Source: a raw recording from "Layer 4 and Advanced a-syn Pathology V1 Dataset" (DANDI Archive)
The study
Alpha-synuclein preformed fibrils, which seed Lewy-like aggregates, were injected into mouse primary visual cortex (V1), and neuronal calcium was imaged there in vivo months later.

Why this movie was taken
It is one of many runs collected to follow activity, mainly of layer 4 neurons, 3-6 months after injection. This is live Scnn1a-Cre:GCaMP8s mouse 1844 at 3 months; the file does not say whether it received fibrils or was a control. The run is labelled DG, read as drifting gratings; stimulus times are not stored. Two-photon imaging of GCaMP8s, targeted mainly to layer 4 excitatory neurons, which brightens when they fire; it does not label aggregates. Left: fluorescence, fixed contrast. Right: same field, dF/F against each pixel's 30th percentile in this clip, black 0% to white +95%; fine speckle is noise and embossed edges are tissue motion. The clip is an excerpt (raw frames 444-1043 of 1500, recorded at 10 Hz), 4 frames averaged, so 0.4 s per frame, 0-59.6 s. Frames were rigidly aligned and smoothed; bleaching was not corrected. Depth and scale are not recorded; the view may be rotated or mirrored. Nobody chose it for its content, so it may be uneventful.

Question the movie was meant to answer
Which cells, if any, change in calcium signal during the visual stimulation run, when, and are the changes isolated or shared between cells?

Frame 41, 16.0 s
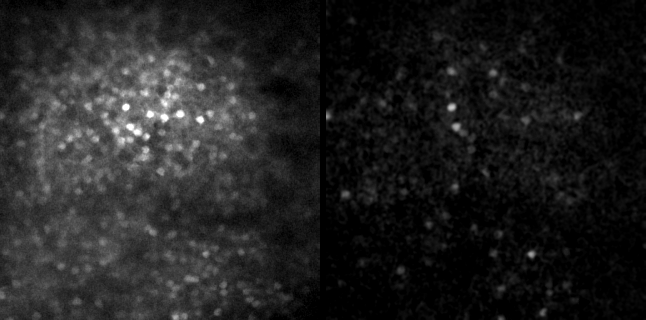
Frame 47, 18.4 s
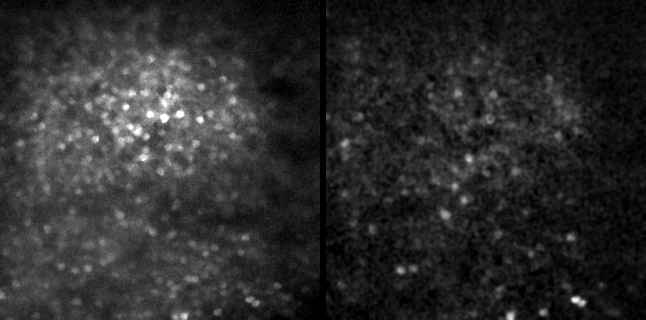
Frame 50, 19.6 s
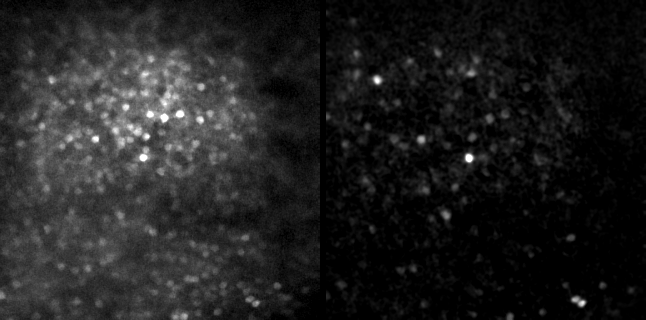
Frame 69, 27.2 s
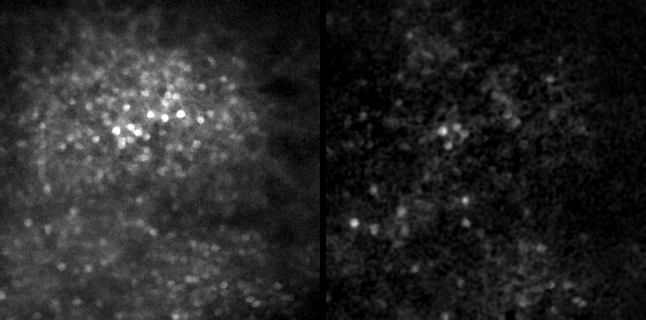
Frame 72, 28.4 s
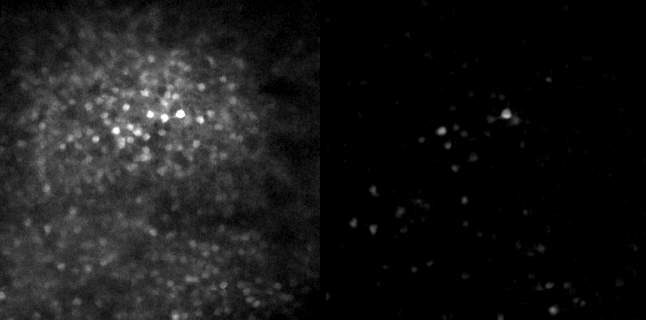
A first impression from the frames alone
The same scattered neurons appear to reassemble near 10-12 s and 39.6 s, and two of them again near 56 s. Seen: by position, the same four somata seem elevated together at about 10.0-11.6 s and again at about 39.6 s. The outer-edge and side-edge neurons stay raised into 40.8-42.8 s. The central bright soma and inner-flank neuron are together once more at 56.0-57.6 s. The notes describe these as new handovers and do not identify returning cells. Inference: the intervals, roughly 28 s and 16 s, are near multiples of the 4 s beat, so a repeated grating recruiting similarly tuned cells is plausible. The separation of the cells makes optical spillover an unlikely cause. With few episodes and many cells, chance overlap remains possible, and membership is not identical each time: the inner-flank neuron was already active from about 6 s.

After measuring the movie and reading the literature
A few scattered visual neurons fire together again
In one minute of film from a mouse's visual cortex, a handful of far-apart nerve cells brightened together near 10 seconds and again near 39 seconds, which a repeated visual pattern would explain, but stimulus times were not saved and no other film we opened showed a comparable group repeat.

What cannot be shown comes first. Stimulus times and behaviour are absent, so the proposed cause, a repeated grating, is untested. A shared-onset count for the 10 and 39 s cycles (9 cells, about 4 expected) fails family-wise correction (p=0.17), and none of five other movies shows a group repeat.

The reader's pixels are nevertheless right. The four cells are the same each time (centres within about 1-2 px), and 4 of 4 exceed 20% dF/F together in two episodes only, 10.4-11.6 s and 39.6-40.0 s. The outer-edge (A) and side-edge (B) neurons stay raised to 42.4 s, and the inner-flank (C) and bright central (D) neurons are strong at 56 s. Corrections: A is dark at 10.0 s; A is also raised at 56 s (32%), making three of four; and C and D were already active from about 6 s.

Is the repeat more than chance? The onset maps of the 10.4 and 38.7 s cycles are the most alike of 91 pairs (r=0.61; 0 of 400 permutations family-wise). With all four cells masked the pair still ranks first (r=0.34, family-wise p=0.003-0.02), and the raw left panel agrees (p=0.007). But the effect is small. Masking two further somata as well, at (57,103) and (223,292), leaves nothing (p=0.11). Without A and B alone, significance depends on capping brightness (p=0.27 or 0.037). Ten of the 19 cells of the first cycle did not return. So I count one repeat of a handful of cells among 153, not a population pattern.

The 56 s event does not resemble the 10 or 39 s maps (r=0.05, 0.11). It resembles 6.4 s (r=0.54), but that is essentially one cell, C, so a second group is not established.

Processing is an unlikely source. Residual shifts are under 0.5 px; averaging four frames only blurs order within 0.4 s; the result survives without dF/F. Focus was not measured. The excerpt shows 600 of 1500 frames, so the recurrence rate is unknown.

A repeated grating remains the best explanation (inference, about 60%): onsets follow a 4 s beat in all three movies of this mouse, though not above the null in the other mice's two grating runs. Intrinsic or state-driven reactivation (20%) and chance (18%) stay open. The nearest opened work, PMC8376248, already reports V1 groups that recur above shuffles; what is left here is one layer 4-targeted example. Nothing bears on fibril pathology. No source paper was found.

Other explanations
1. Intrinsic or behavioural-state reactivation not tied to grating identity, about 20%. For: no behaviour or stimulus record; whole-field signal varies by about 20%. Against: selective, beat-locked recruitment; the spontaneous run showed only a single-cell repeat, though it is one run in another mouse with few onsets.
2. Chance overlap of sparse beat-locked cells, picked by eye, about 18%. For: onset-count family-wise p=0.17; result rests on about 4-6 cells and one repeat. Against: map tests family-wise p=0.003-0.02 without the reader's four cells, and p=0.007 in the raw panel.
3. Motion, focus, spillover or display processing, about 2%. Against: residual shift at most 0.45 px, round somata 49-134 px apart, B silent at 56 s while A, C and D are up; same result without the dF/F step. Focus (z) was not measured.
4. Different cells mistaken for the same, under 1%.
5. Fibril-related synchrony: cannot be assessed; treatment unknown, aggregates unlabelled.

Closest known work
Nearest: PMC8376248 (passages opened): ensembles of coactive layer 2/3 neurons in awake mouse visual cortex recur above shuffled data, in spontaneous and grating-evoked activity. Same: recurring V1 groups tested by shuffling. Differs: layer 2/3, one grating shown 50 times, days to weeks, no fibrils. Left as new here: only one example in layer 4-targeted cells, in a fibril-study mouse of unknown treatment; no new principle.
PMC7092962 (passages opened): about 90% of mouse V1 layer 4 neurons respond to drifting gratings. Same: layer and stimulus type. Differs: tuning, not recurrence of named cells.
PMC4974656 (abstract only): salt-and-pepper map with weak clustering of tuning; would explain why similarly responding cells are far apart.
PMC6971207 (passages opened): Scnn1a-Cre layer 4 calcium imaging with gratings, prism endoscopy, familiarity effects.
PMC8643497 (passages opened): fibril-seeded mice, awake somatosensory layer 2/3, raised activity and synchrony; different area, layer and injection site.
PMC4338011 (passages opened): V1 population patterns during gratings, awake vs anaesthetised; no fibrils.

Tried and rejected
- Two recurring groups, A+B and C+D: narrowed. The 6.4/54.9 s map match is essentially cell C (family-wise p=0.97 without C).
- 'Comparable repeats in other movies': withdrawn. Each significant pair elsewhere is one cell.
- 56 s as a return of the 10 or 39 s group at map level: r 0.05 and 0.11, not supported, although A, C and D are individually raised.
- Left-panel traces for D: saturated in 149 of 150 frames.
- First whole-trace shift null was invalid for similarity and co-elevation: clip ends wrap next to each other. Corrected with circular-lag limits.
- First onset-count test excluded saturated cells and missed the 10/39 s pair; redone. Power for injected repeats of 4-10 cells was 38-75%.
- Count test ranks 2.2/26.6/30.6 s pairs above 10/39 s (5 shared vs 1); these are not leading pairs in the maps and were not pursued.
- Mean map correlation over all pairs is not raised in the main movie (p=0.96): no general recurrence.
- Cross-session cell match: no reliable registration.
PROCESSING: 4-frame averaging blurs order within 0.4 s but cannot make separate cells rise twice; the fixed per-pixel baseline cannot create synchrony, and the raw panel gives the same result. The 1200 to 600-of-1500-frame excerpt issue: only 600 of 1500 frames are seen, about 15 of 37 cycles, so how often the group recurs is unknown.

